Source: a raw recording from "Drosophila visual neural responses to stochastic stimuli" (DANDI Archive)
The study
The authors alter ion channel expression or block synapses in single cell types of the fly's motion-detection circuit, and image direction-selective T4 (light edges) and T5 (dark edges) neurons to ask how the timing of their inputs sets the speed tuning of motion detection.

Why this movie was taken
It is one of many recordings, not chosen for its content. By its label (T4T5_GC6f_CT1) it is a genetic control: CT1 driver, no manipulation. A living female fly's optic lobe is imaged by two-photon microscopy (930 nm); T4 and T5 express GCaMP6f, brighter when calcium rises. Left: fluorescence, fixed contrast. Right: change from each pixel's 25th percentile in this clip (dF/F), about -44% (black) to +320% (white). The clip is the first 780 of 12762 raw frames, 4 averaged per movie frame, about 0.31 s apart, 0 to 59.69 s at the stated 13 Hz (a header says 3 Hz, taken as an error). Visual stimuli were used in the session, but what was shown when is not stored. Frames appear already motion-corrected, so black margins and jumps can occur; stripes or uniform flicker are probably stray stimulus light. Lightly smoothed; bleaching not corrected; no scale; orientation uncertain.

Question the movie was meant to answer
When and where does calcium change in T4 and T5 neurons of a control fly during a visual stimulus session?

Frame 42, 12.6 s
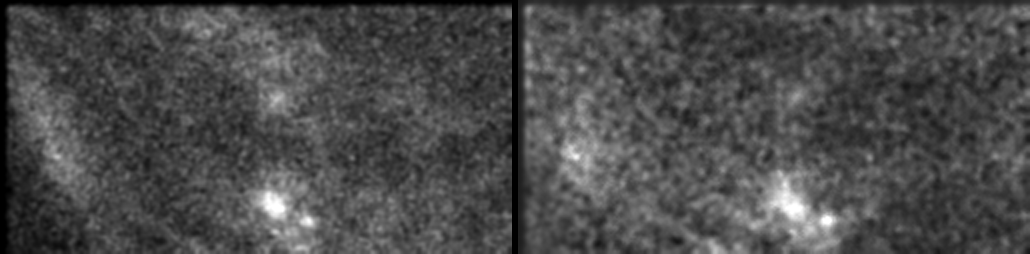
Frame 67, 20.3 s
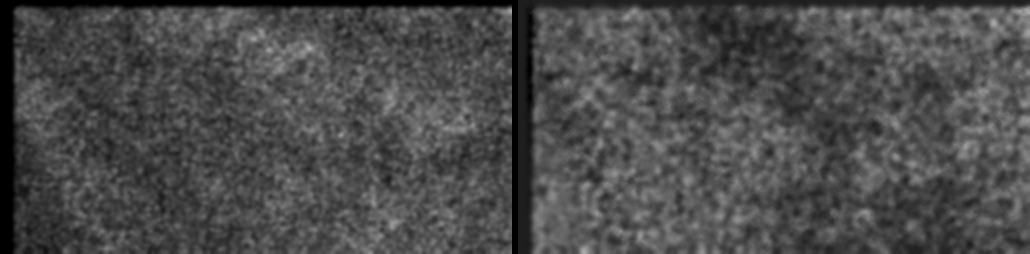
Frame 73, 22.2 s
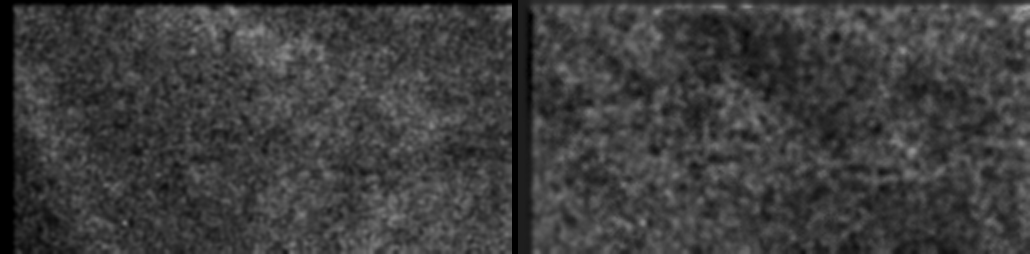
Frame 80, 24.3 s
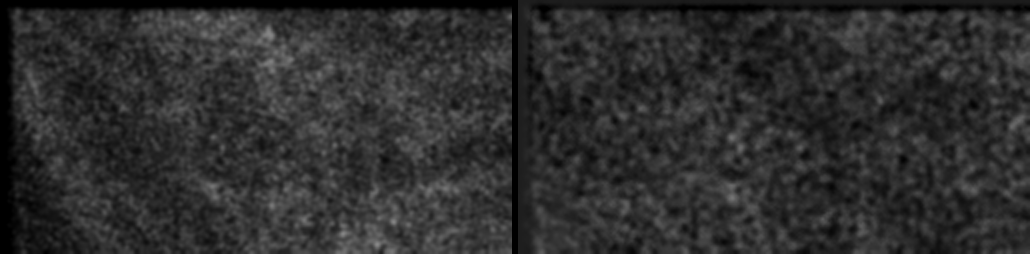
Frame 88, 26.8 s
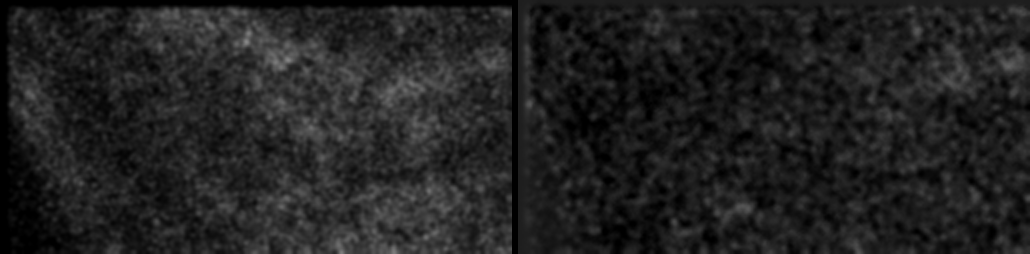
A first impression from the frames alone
Responses fit two rise-fall pairs of moving edges, with the travel direction reversed between pairs. Seen: during the first light rise activity runs toward the lower field edge late in the rise (11.7-13.2 s), and during the first fall it runs the same way, again late (24.6-25.2 s). During the second rise the lower cluster and outer band lead at 34.2-34.5 s, early in the rise, and the upper-margin cluster follows at 35.4 s. During the second fall activity runs from the lower edge to the upper margin, again early (46.5-47.7 s). The strongest moments within each pair are about 12.3 s apart (12.6 to 24.9 s; 34.5 to 46.8 s). Inference: a light edge then a dark edge cross one way, then both cross the other way, so the same columns are reached late in one pair and early in the other. Order and phase within the light change agree, which the notes did not combine. This could recover part of the missing stimulus log. The second rise is the least tidy case because the arbor and margin were already active before it.

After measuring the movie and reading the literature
Fly motion cells reveal the hidden stimulus order
In six of six flies, activity in motion-detecting cells swept across the tissue and then back again as a screen slowly brightened and dimmed, which fits a bright and a dark edge moving one way and then the reverse, although what was actually shown is not recorded.

What was on the screen is not stored, and later cycles could not be examined, so the stimulus itself is inferred.

T4 and T5 cells form an ordered map of visual space (established knowledge). An edge crossing a screen should light the map in sequence, and one coming back should light it in reverse. The first reader proposed this, and the pixels agree.

In the main movie stray light rises and falls twice. Four brief calcium sweeps accompany these changes, at 12.70, 24.85, 34.54 and 46.90 s. Peak time correlates with horizontal position at +0.30, +0.84, -0.71 and -0.94: two sweeps one way, two the other. They fall when the light change is 83, 87, 37 and 25% complete, so late, late, early, early.

All five other flies show four sweeps at similar times. Counting the main movie, the rises reverse in 6 of 6 flies and the falls in 5 of 6. In rec_15982962 the second fall has the wrong sign, on seven blocks.

Motion out and back at one speed predicts that the two peak times at a site add to a constant. For the rises this beats shuffled pairing in 5 of 6 flies, and for the falls in 3 of 3 testable. The main movie's falls share no site, so they are not tested this way. rec_15982816 fails the rise test on six blocks and does not follow the late/early rule, though its order by position reverses. Its light trace is weak. Rise phase could be measured in only three flies.

An argument from direction-specific layers did not survive a chance comparison except in one fly, and I have dropped it.

Could processing have made this? Averaging four frames blurs timing to 0.31 s but cannot reverse an order. Background subtraction is needed to see order in the main movie's falls, where stray light dominates. A different background rule gives the same signs there, and three other flies show all four orders without any subtraction. The one-minute excerpt limits the result to one out-and-back cycle per fly.

I put an out-and-back light and dark edge at about 90%. The biology is known: PMC13211874 begins T4/T5 recordings with such edges and uses response timing, as does PMC8769539. The source paper could not be opened. What remains is a practical recovery of missing stimulus timing in six files.

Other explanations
Full-field flashes or slow luminance ramps (about 2%): these predict fixed site order. Against: reversal in 6 of 6 rises and 5 of 6 falls, mirror sums in 5 of 6.

Same direction in both pairs (about 1%): same evidence against.

Moving bars or gratings plus a separate brightness change (about 4%): can give reversed order, but would not by itself tie sweep phase to the light change or leave a plateau of about 8 s. Not excluded by a log.

Another stimulus in which the bright area grows and shrinks, not a straight edge (about 3%): site order alone cannot exclude this.

Brain motion or registration (about 1%): frame shifts occur near sweeps (frames 43-45), but the spots are local and ordered, times match across flies, and quiet windows have 0-4 active blocks.

Processing artefact (below 1%): see full report.

Spontaneous waves (below 1%): would not share times across six flies.

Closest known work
Nearest: PMC13211874 (opened). Another laboratory's T4/T5 recordings always started with ON and OFF edges moving in four directions, used to pick terminals by contrast, direction and response timing. Same kind of opening stimulus and same response logic. Different dataset, pseudorandom order, and no recovery of a missing log.

PMC8769539 (opened at passages): ON/OFF edges, GCaMP6f in T4/T5, retinotopic organisation, response timing used for clustering. Same biology.

PMC5047565 (opened at passages): different motion directions activate different lobula-plate regions; gratings.

PMC5582866 (abstract only): T4 responds to brightness increments, T5 to decrements, four subtypes each.

What is left as new: only the recovered order and timing of the opening stimulus in these particular files.

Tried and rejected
Direction-layer argument, dropped: dark edges moving opposite ways share few sites (0/13, 0/7, 27/96, 6/28, 7/42, 1/38), but against chance within responsive blocks only rec_15983435 stands out (1 seen, 10.8 expected); the main movie expects just 1.2. Same-direction R2-F2 overlap is near chance in all six (9/10.9, 7/6.4, 94/84.2, 17/14.7, 27/30.2, 46/48.2).

T4-only versus T5-only strata: the main movie's outer band lights only on rises, but other flies are mixed. Not claimed.

Single motion axis from R1: reverses R2 in 6 of 6 flies but F2 in 4 of 6.

Rise phase in rec_15982450, rec_15983311 and rec_15983435: light trace contaminated, giving impossible fractions (below 0 or above 1). Not used.

No background subtraction: order survives in all four sweeps in rec_15982450, rec_15982816 and rec_15983435, not for the falls in the main movie.

A third rise begins near 57 s, but the clip ends.

